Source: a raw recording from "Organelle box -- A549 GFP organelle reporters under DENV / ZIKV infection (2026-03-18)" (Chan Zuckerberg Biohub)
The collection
Live A549 human lung adenocarcinoma cells, each well carrying one of six GFP-tagged organelle markers, were imaged in two uninfected wells, a Dengue virus well and a Zika virus well per marker. It allows organelles and cell shape to be compared across these conditions. Nobody chose this field for what it shows, so it may be uneventful.

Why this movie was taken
It is one of 8 ATP1B3 fields in the Zika virus well, D5. Left: GFP-tagged ATP1B3, a plasma membrane marker, as the archive's maximum projection, which may not span the cells' whole depth (gamma 0.7, reduced in size; the brightest parts can saturate). Right: label-free phase, one plane, reconstructed from brightfield. Spinning-disk confocal; 0.353 µm per pixel. Four frames, at 0, 6, 12 and 18 h after the first; filming began a few hours after virus was added, exact delay and dose not given. No channel reports which cells are infected. Cells can move, divide or detach unseen between frames. Contrast is fixed across this marker's movies; bleaching, drift and focus are uncorrected. Fields of one well may overlap and are not independent replicates.

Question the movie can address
Do ATP1B3 signal, cell shape or cell number change over 18 h in the Zika virus well, and how does this compare with uninfected and Dengue virus wells?

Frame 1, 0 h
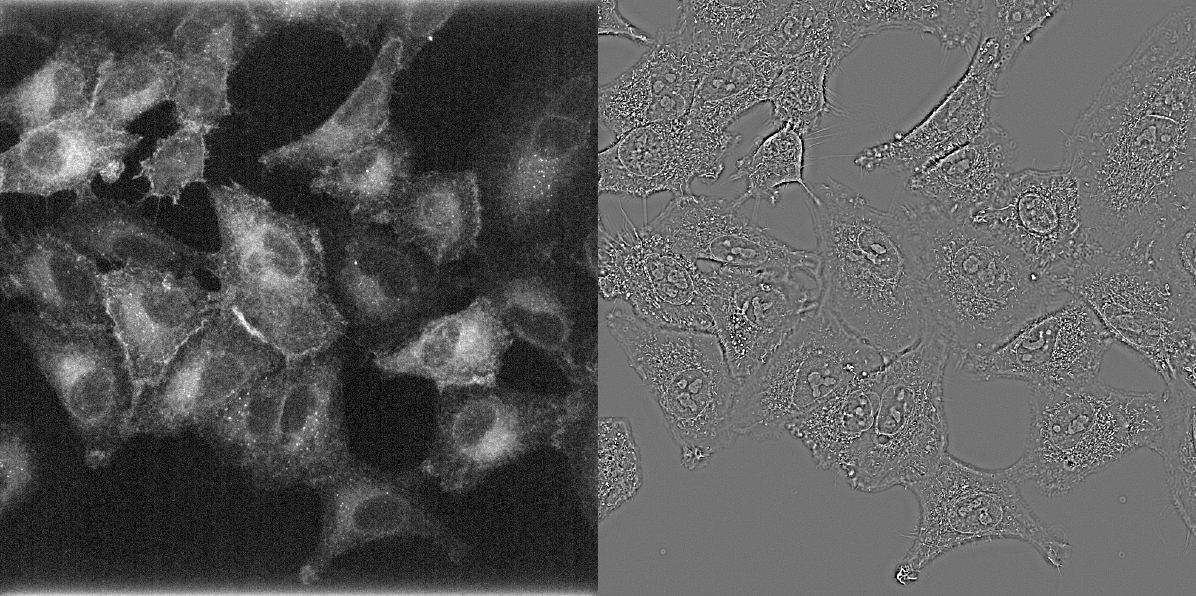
These are A549 cells, a human lung epithelial line, growing as a patchy sheet with open ground between groups. Their GFP tag is on ATP1B3, the β3 subunit of the sodium-potassium pump. From other work, β subunits pair with the catalytic α subunit in the ER, which allows the pump to leave through the Golgi for the cell surface, where it maintains the ion gradients that set cell volume and membrane potential. Zika virus replicates on remodelled ER membranes and its glycoproteins use the same secretory route, so infection could affect pump delivery, or later the cell's volume and attachment.

At this point ATP1B3 lies along cell margins, spiky protrusions and cell contacts, with one especially bright contact that may be overlapping or steeply folded membrane. Much of it is also inside: a haze beside the nucleus and faint nuclear rims fit pump in the ER and Golgi, while scattered puncta are probably endosomes or lysosomes. Signal differs widely between neighbours, probably through expression and cell thickness.

Most cells are flat, with intact nuclei and clear nucleoli; a small spiky cell touching its neighbours by thin fibres looks partly retracted. Nothing here identifies infection, and this hours-old exposure shows no widespread cell damage.

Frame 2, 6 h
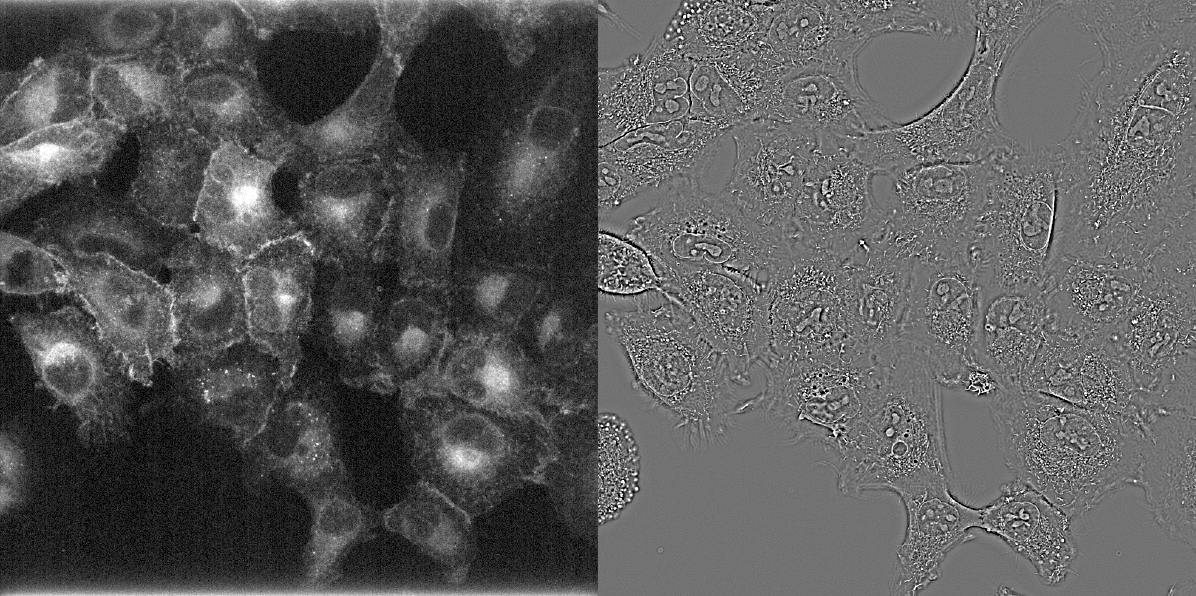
In many cells, ATP1B3 has gathered into a compact patch beside the nucleus, where most had a broader haze at 0 h. In several of them the patch lies within a dense granular mass that presses into the nucleus, leaving it notched. ER, Golgi and other membranes have probably packed together there. In other work, Zika replication vesicles cluster on one side of the nucleus at the microtubule-organising centre of A549 cells (PMC13288479) and Zika draws ER into a perinuclear compartment (PMC10754076). Uninfected fields of this dataset mostly keep a broad crescent of pump beside the nucleus, so filming and spreading alone do not readily give this pattern; with no infection marker, Zika remains the probable cause, not a shown one. Pump still outlines margins and contacts, and typical signal over the cells has not fallen.

The sheet has also filled in: flat cells occupy much of the gap around the spiky cell, which can no longer be identified. Where one spread cell stood at the lower edge there are now two smaller, touching cells, probably daughters, though division was not seen. At the left edge one cell has rounded up and a second, already there at 0 h, looks rounder and more granular; either could be entering mitosis or losing attachment. Small round vacuoles or droplets now sit near the nucleus in at least two cells. Most others remain spread with clear nucleoli.

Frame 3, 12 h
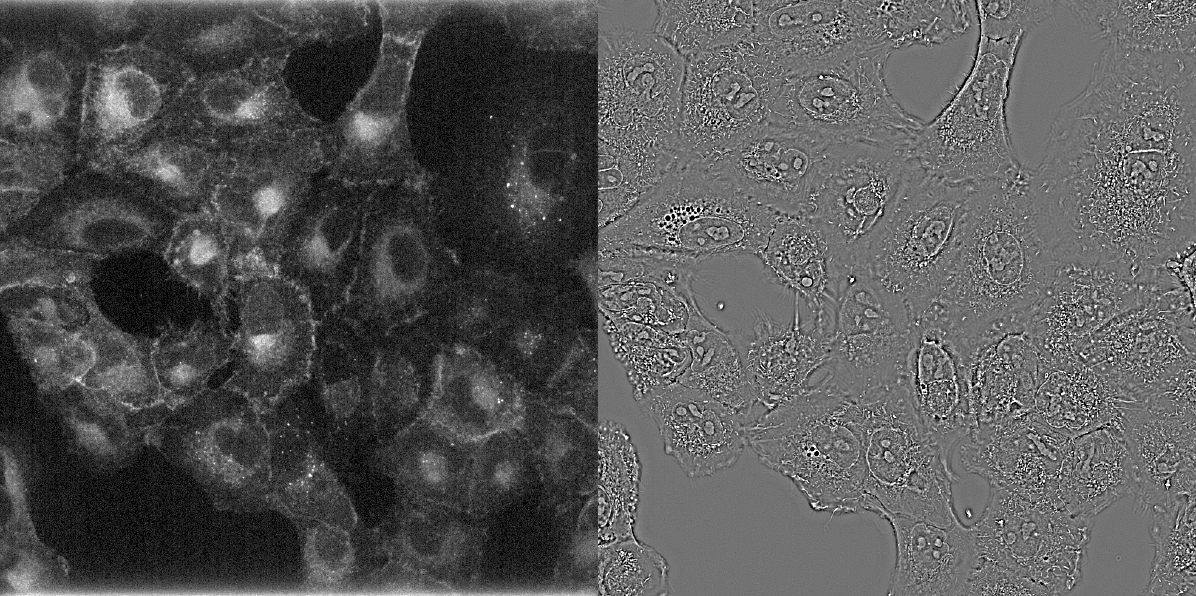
The cells keep rearranging as a live sheet, while ATP1B3 stays concentrated in compact patches beside many nuclei, so this is a sustained distribution. Typical signal over the cells has dropped by roughly 10 to 20% since 6 h, and several margins look fainter. Another Zika field falls similarly, whereas three uninfected fields filmed the same way hold or gain signal, so bleaching alone is unlikely. Less pump, slower renewal or thinner cells could explain it; reduced delivery to the surface is not shown.

Cells have pulled apart to open a hole at the left of the sheet, while the gap between the two lower cells has nearly closed. The rounded upper cell at the left edge has given way to closely packed, attached cells, which favours respreading or division over death; the lower one remains granular, now with a neighbour below it.

The small vacuoles or lipid droplets that one cell beside the new hole held at 6 h are now larger and crowded near its nucleus. In other work Zika can cause ER-derived vacuoles (PMC6971992), but one cell cannot establish that here. One compact, sharply edged body on the right contains a nucleus and a round granular mass, about 12 µm across, flattening the nucleus against its other end. It may be a retracting cell, or a packed membrane mass and nucleus standing up from a flat one. Widespread loss is absent.

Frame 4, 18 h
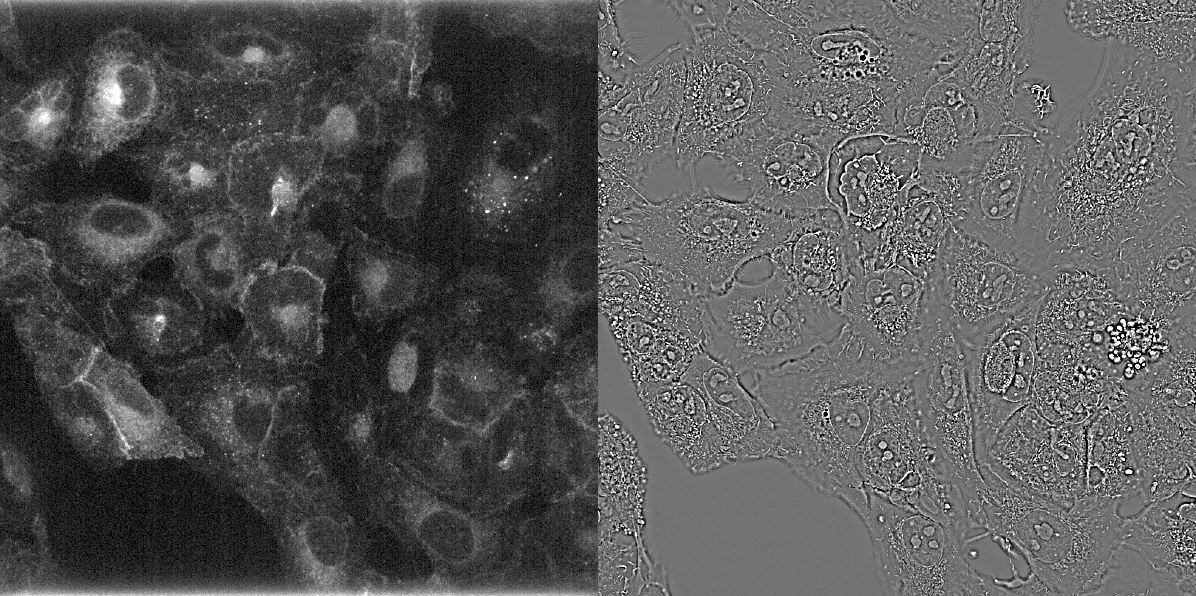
Packed masses beside the nucleus are now the most striking change inside the cells, while the sheet stays attached and motile. Two cells hold smooth, ATP1B3-filled ovals that coincide with granular masses set against the nucleus; the sharper one, about 10 by 17 µm, presses its nucleus into a crescent. Both probably have precursors at 12 h: a round granular mass with faint pump in one cell and a compact bright patch in the other. Nuclear deformation argues for a body inside the cell, fitting packed ER and Golgi and perhaps a viral replication compartment, but an engulfed body is not excluded. Elsewhere some patches have tightened into bright spots or short streaks. Margins in several cells and a bright contact at the lower left still carry pump, and typical signal stays near its 12 h level.

Cells have spread over most of the hole at the left and the large gap near the top, although a new gap has opened at the upper left. On the right, a cluster of rounded bodies lies over the sheet, fitting an apoptotic cell's remains; its death was not seen, and it may have drifted in from outside the field. Near the centre, a cell has a thick, folded outline and may be retracting.

The cell vacuolated at 12 h, traceable by position and by its pump-ringed nucleus, no longer shows its cluster, so that state was reversible; a cell near the top now has one. None of this identifies infected cells.

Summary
ATP1B3 is the sodium-potassium pump's β3 subunit. From other work, only pump assembled from α and β leaves the ER for the Golgi and surface (PMC8192048), where it maintains ion gradients and cell volume. At 0 h, pump marked cell margins, spikes and contacts, with a broad haze beside many nuclei and scattered puncta. By 6 h, many cells held a compact juxtanuclear patch, several within a granular mass that notched the nucleus, and patches persisted at 12 h. At 18 h some were tight spots or short streaks, and two cells had pump-filled ovals in such masses, one bending its nucleus into a crescent. Margins and contacts stayed labelled in several cells, but typical signal dropped between 6 and 12 h. Meanwhile the cells behaved as a motile sheet: they filled gaps by 6 h, opened a hole by 12 h and mostly closed it by 18 h, when another small gap had opened. Most remained spread with clear nucleoli. Damage was limited to a few possibly retracting cells and, at 18 h, one cluster of rounded bodies that looks apoptotic.

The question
ATP1B3 shifts from haze to compact juxtanuclear patches between 0 and 6 h, and typical signal over the cells is about 10 to 20% lower at 12 and 18 h than at 6 h. Another Zika field shows both changes. A Dengue field has some compact patches against notched nuclei and a signal drop mainly by 18 h. Three uninfected fields from two wells keep mostly broad crescents of pump, and their signal holds or rises. Cell shape and number do not set this field apart: nuclei rise from roughly 26 to 37 by hand count, the sheet covers more ground, and the uninfected sheets spread too. Six-hour gaps could hide individual deaths. With one to three fields per condition and no infection marker, this is a consistent difference, not proof that Zika virus caused it.

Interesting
First, the granular masses that notch nuclei and hold ATP1B3 from 6 h, ending in two filled ovals, could be ER and Golgi packed around a replication compartment. In other work, Zika replication vesicles cluster on one side of the nucleus in A549 cells (PMC13288479). I am fairly sure they are inside cells, less sure what they contain; an engulfed body is possible. Staining for double-stranded RNA, viral envelope, ER and Golgi, with full-depth stacks, would test this.

Second, pump concentrates inside as typical signal falls. This could mean slowed export, lower synthesis or faster turnover, or thinner cells. The pattern is fairly clear, its cause is not. A pulse of newly made tagged ATP1B3, surface labelling and density-matched uninfected cells would separate these.

Third, vacuoles appear in one cell by 6 h, crowd it at 12 h and are gone at 18 h, when a different cell near the top is crowded. They may be swollen ER, endosomes or lipid droplets, and at least in the first cell they are transient. Confidence is moderate for the tracking and low for identity. Frequent imaging with lipid, endosome and ER dyes, followed by staining for viral antigen, would identify them.

